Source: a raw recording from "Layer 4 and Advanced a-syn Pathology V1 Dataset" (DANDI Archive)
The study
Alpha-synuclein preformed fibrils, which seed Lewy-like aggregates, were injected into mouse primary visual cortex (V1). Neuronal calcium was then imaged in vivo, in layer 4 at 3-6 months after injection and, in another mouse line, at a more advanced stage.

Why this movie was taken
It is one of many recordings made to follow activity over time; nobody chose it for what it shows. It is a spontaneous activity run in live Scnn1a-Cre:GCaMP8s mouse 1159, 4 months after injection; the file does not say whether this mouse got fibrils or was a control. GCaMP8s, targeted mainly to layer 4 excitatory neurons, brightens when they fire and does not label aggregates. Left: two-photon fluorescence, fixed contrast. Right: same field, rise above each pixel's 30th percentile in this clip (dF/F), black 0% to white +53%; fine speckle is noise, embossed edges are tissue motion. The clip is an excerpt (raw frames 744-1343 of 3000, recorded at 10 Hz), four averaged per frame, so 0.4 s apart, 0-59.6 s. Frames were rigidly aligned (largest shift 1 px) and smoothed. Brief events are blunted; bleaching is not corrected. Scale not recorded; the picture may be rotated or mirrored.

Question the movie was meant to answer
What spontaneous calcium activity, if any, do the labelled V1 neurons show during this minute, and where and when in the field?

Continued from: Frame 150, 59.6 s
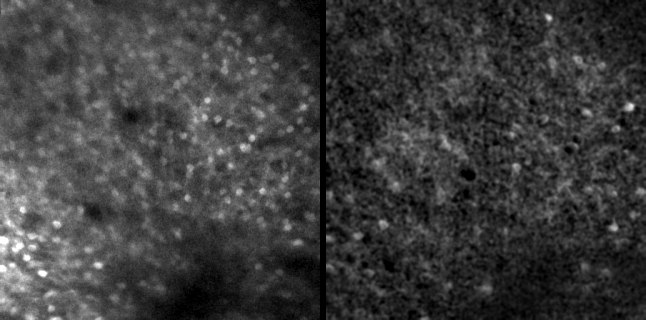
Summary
Layer 4 excitatory neurons receive thalamic input and excite one another, and can fire without a stimulus. Spikes admit calcium, which GCaMP8s reports until the cell clears it. Here that activity was sparse and staggered: about 50 of some 350 resolvable somata rose by more than a fifth above their surroundings at some point, usually one to a few at a time. The field began near baseline, and single somata rose by 2.0-5.2 s. A mid-field neuron burst at 3.2-6.0 s and again at 15.2 s, followed by a loose far-edge group at 16.4-16.8 s. The broadest episode came at 18.0-18.4 s, when about 17 somata were raised together. A lull near 22-23 s was broken by one long-active soma at the field's edge. Brief single-cell events returned at 24.8-31.2 s. Some neurons then stayed high for seconds: one far-edge cell from about 34.4 to 48 s and again from 52.4 s to near the end, and a cluster-margin cell and a second far-side cell from about 46-47 to 52.4 s. Field-wide swings recurred, lowest at 37.2 s. In the troughs resting somata kept their pattern while their haze dimmed, and more somata were raised on crests (about seven) than in troughs (about two), so shared neuropil activity is the likelier main cause. Small tissue movements accompany some crests, chiefly at 17.6-18.0, 26.0-26.4 and 36.4 s. No population-wide burst appeared.

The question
The movie largely answers this. It shows spontaneous calcium rises in individual somata across the sparse field, mid-field and cluster margin. The most secure are cells that rose or stayed high while the background fell: the mid-field neuron at 15.2-15.6 s, a neuron at the upper cluster margin at 27.2-27.6 s, and the far-edge neuron at 38.0-42.8 s and again at 52.4-57.6 s. A different cluster-margin neuron and the second far-side neuron were secure at 47.6-51.6 s, also in raw fluorescence. Weak events, process-like streaks and changes inside the bright cluster are less certain because of small movements. Spike counts and coupling cannot be read here, and neither can any effect of fibrils.

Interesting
1. One mid-field soma fired in at least five bouts, at about 3-6, 15-21, 40, 44-45 and 50-52 s, and between them sank below its own baseline, as at 26.0 and 59.6 s. Its percentile baseline probably includes calcium from frequent low-rate firing, since the surrounding somata show no matching change of focus. I am fairly confident of the bouts, less so of the tonic firing. Cell-attached or faster imaging of this cell type would test it.

2. The touching pair seen at 0.0 s is among the brightest in the sparse field, yet its larger partner never rises more than about a tenth, while the other rises by about a quarter at 45.6-48.4 s. Heavy expression, high resting calcium or impaired health could explain the quiet one. The mismatch is fairly secure, its cause is not. Lifetime imaging of a suitable calcium sensor, evoked responses and histology could separate these.

3. The field-wide swings look like shared network activity. They are coherent across the field, reverse within a second, hardly follow lateral movement and carry more active somata on their crests. In another run from this mouse the soma pattern does change with field level, so movement can matter elsewhere. A calcium-insensitive red marker, with pupil and locomotion tracking, would settle how much is neural.

